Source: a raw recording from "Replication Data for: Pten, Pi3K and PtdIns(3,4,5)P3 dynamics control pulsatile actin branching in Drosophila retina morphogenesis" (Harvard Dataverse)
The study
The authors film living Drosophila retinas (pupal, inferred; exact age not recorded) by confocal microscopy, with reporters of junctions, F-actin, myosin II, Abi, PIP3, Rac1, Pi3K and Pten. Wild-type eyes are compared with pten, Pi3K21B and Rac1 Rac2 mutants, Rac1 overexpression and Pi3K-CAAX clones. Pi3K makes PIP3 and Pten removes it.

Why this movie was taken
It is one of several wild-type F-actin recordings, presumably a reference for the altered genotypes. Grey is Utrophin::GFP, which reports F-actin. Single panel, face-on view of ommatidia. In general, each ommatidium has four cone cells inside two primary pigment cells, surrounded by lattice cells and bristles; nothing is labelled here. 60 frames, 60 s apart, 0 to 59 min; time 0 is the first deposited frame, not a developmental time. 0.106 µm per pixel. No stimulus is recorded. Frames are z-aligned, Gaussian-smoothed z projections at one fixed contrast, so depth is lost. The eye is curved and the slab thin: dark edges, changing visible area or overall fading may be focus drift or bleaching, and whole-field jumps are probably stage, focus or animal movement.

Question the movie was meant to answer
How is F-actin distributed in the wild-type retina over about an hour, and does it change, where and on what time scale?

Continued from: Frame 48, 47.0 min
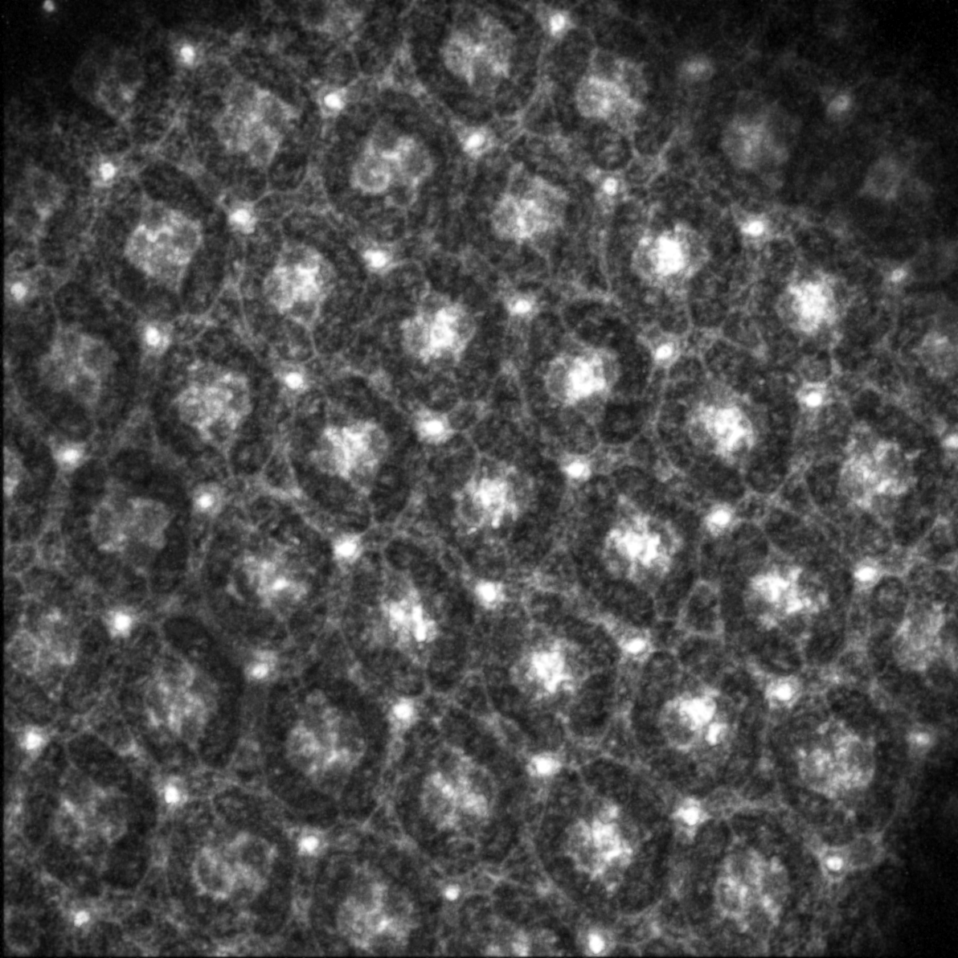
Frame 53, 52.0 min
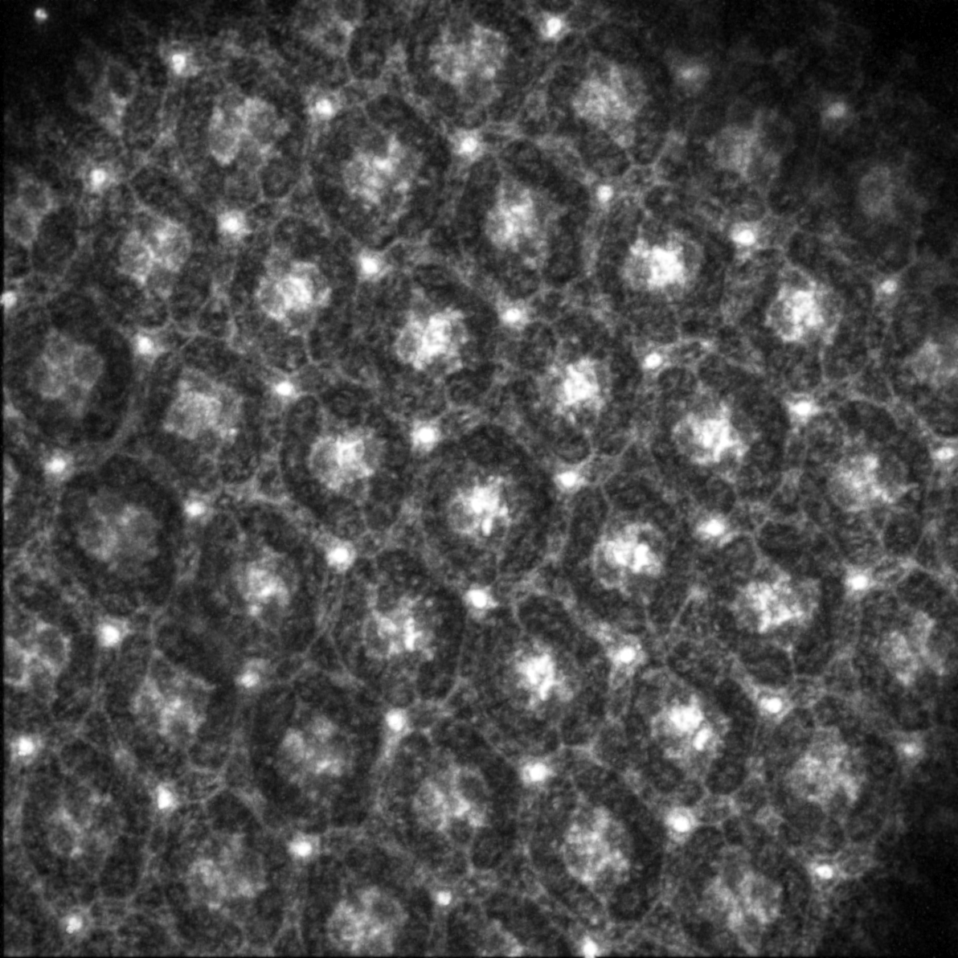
The primary pigment cells continue to lose and rebuild apical F-actin, and the ommatidia of the last interval move into their next phase. The ommatidium just below centre, speckled at 47 min, thins to its sparsest at 49 to 51 min and is already refilling at 52 min, while its right-hand neighbour, darkest at 49 to 50 min, regains speckle by 51 to 52 min. These two neighbours therefore thin and refill almost together here, so opposition between adjacent ommatidia is not a rule. Recurrence still favours reversible network turnover over a one-way loss. The rounded actin-poor patch up and to the right also fills in by about 49 min.

The triangular lattice cell keeps its outline and nearly its size until 50 min, with a base of about 4 to 4.5 µm and only a brief narrowing at 49 min. Its edges then fade, and by 52 min only one bright contact stands out from diffuse actin. The cell more likely regained medial actin, or left the focal plane, than contracted its apical surface. No neighbour exchange is evident.

Central cone cells keep reshuffling dense actin and bristles persist. Toward the left, some cores dim while their pigment cells darken, so depth may contribute there.

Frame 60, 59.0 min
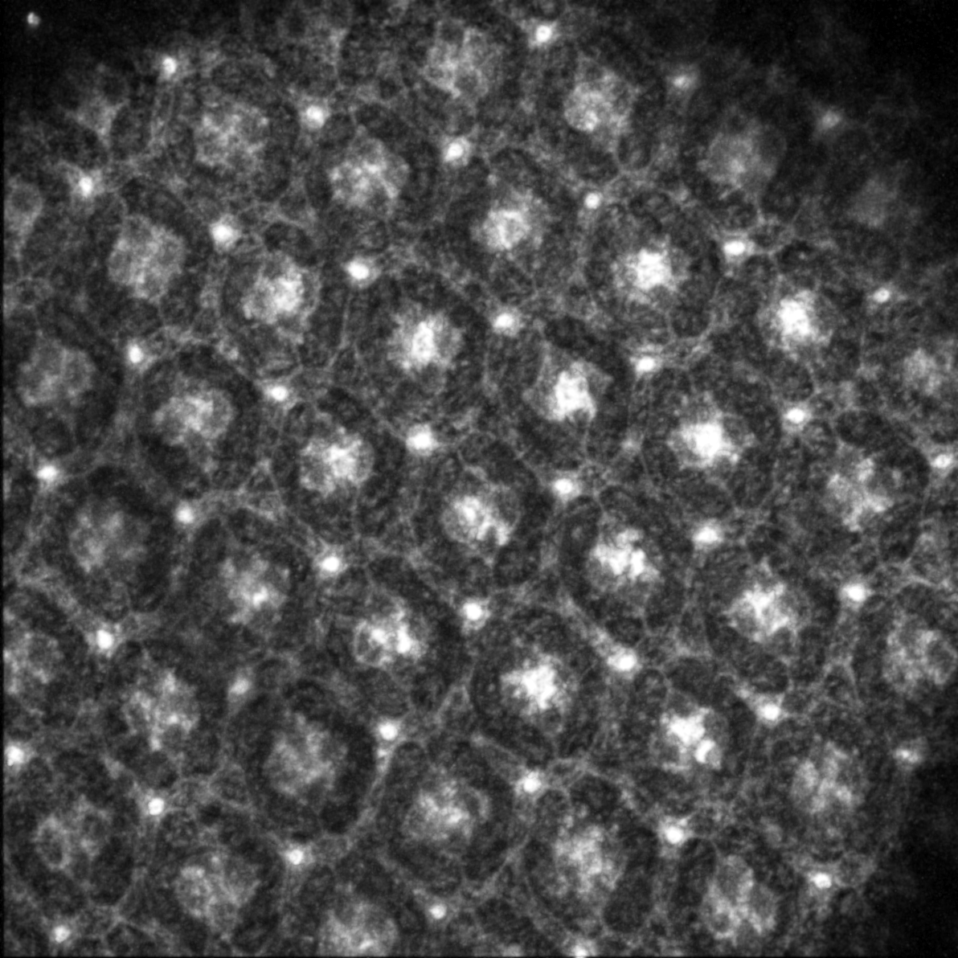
The primary pigment cells complete another round of apical F-actin loss and rebuilding. Just below centre, the ommatidium that was sparse at 49 to 51 min is refilled by about 53 to 54 min and stays fairly speckled to 59 min. The one above and slightly left of it thins most clearly at 56 to 57 min, and the one above and right thins only modestly. Its right-hand neighbour gains a crisp outline by 59 min without a measurable loss of actin, so outline sharpness and actin content need not change together. Over the hour, pigment cell actin in this eye recurs with a period of about 9 to 10 min, clearest in about five ommatidia. Neighbours are on average neither in step nor opposite, which favours control within each ommatidium or cell, probably through shifting actin assembly and contraction.

The lattice contact that brightened at 35 to 40 min brightens again from 53 to 57 min and fades by 59 min, while its cells keep their neighbours. Lattice actin thus comes in local bursts, usually lasting 2 to 5 min.

Cone cells reshuffle dense actin, with clumps keeping some identity for only 2 to 3 min. The wild-type retina keeps its cell pattern and actin-rich cores and bristles throughout. Whether PIP3 tunes this cannot be judged here.

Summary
The wild-type retina holds a stable cell pattern while renewing the actin inside its cells. Cone cells keep dense apical F-actin in ommatidial cores, reshaping its clumps over 1 to 3 min without net loss; photoreceptor actin beneath may contribute. Bristle cells keep compact bright actin, probably stable bundles. The primary pigment cells alternate between a speckled state and a sparser state, often with sharp outlines. In this eye the sparse state returns about every 9 to 10 min, as in one ommatidium sparse near 3, 12, 22 and 32 min and another near 7, 16, 26 and 35 min. Ommatidia run at different phases, and neighbours are on average neither in step nor opposite. One ommatidium opened rounded actin-poor patches at 35 to 37 and again at 46 to 47 min, then filled them. Lattice cell actin comes in local bursts, mostly 2 to 5 min long, without clear neighbour exchange. Local assembly, disassembly and contraction probably drive this; in other work, medioapical actomyosin pulses in pigment and lattice cells, and lattice contacts oscillate (PMC12848579), but myosin and Rac1 are not reported here.

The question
The movie largely answers this. F-actin is concentrated in bristle cells and ommatidial cores, lines lattice cell contacts, and is sparse in primary pigment cells; the 0 and 59 min frames show the same arrangement. It also changes: core clumps over 1 to 3 min, lattice bursts over 2 to 5 min, and pigment cell actin over a cycle of about 9 to 10 min. The cycle is clear in about five of fourteen ommatidia followed and was not clearly seen in a second wild-type recording, so it may depend on age or eye. No travelling wave is established. Depth is lost, so tilt may exaggerate some contrasts, a small jump at 16 to 17 min could do the same, and edge ommatidia are unreliable. The movie sets a wild-type reference but cannot test Pi3K, Pten or PIP3.

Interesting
1. Pigment cell actin recurs about every 9 to 10 min, yet neighbouring ommatidia do not share or oppose a phase. Each cell may run its own cycle of actin assembly and contraction. The recurrence is fairly certain in this eye, its generality is not. Measure actin, myosin II and apical area per cell in full z-stacks of several staged eyes, and cut the lattice between ommatidia to test for weak coupling.

2. One ommatidium opened rounded actin-poor patches beside the cone cells twice, about 10 min apart (35 to 37, 46 to 47 min). These could be local disassembly, network drawn aside by contraction, or an organelle pressing on the cortex. The patches are fairly certain, their cause is not, and this is one ommatidium. Image myosin II, Abi and a membrane or organelle marker with F-actin at intervals of seconds.

3. One lattice contact beside a bristle gained F-actin at 35 to 40 min and again at 53 to 57 min. Such bursts could expand the contact through branched actin or shorten it through myosin. The bursts are moderately certain, their effect is unknown. Track many lattice contacts with junction, Abi and myosin markers, aligning actin to contact length.

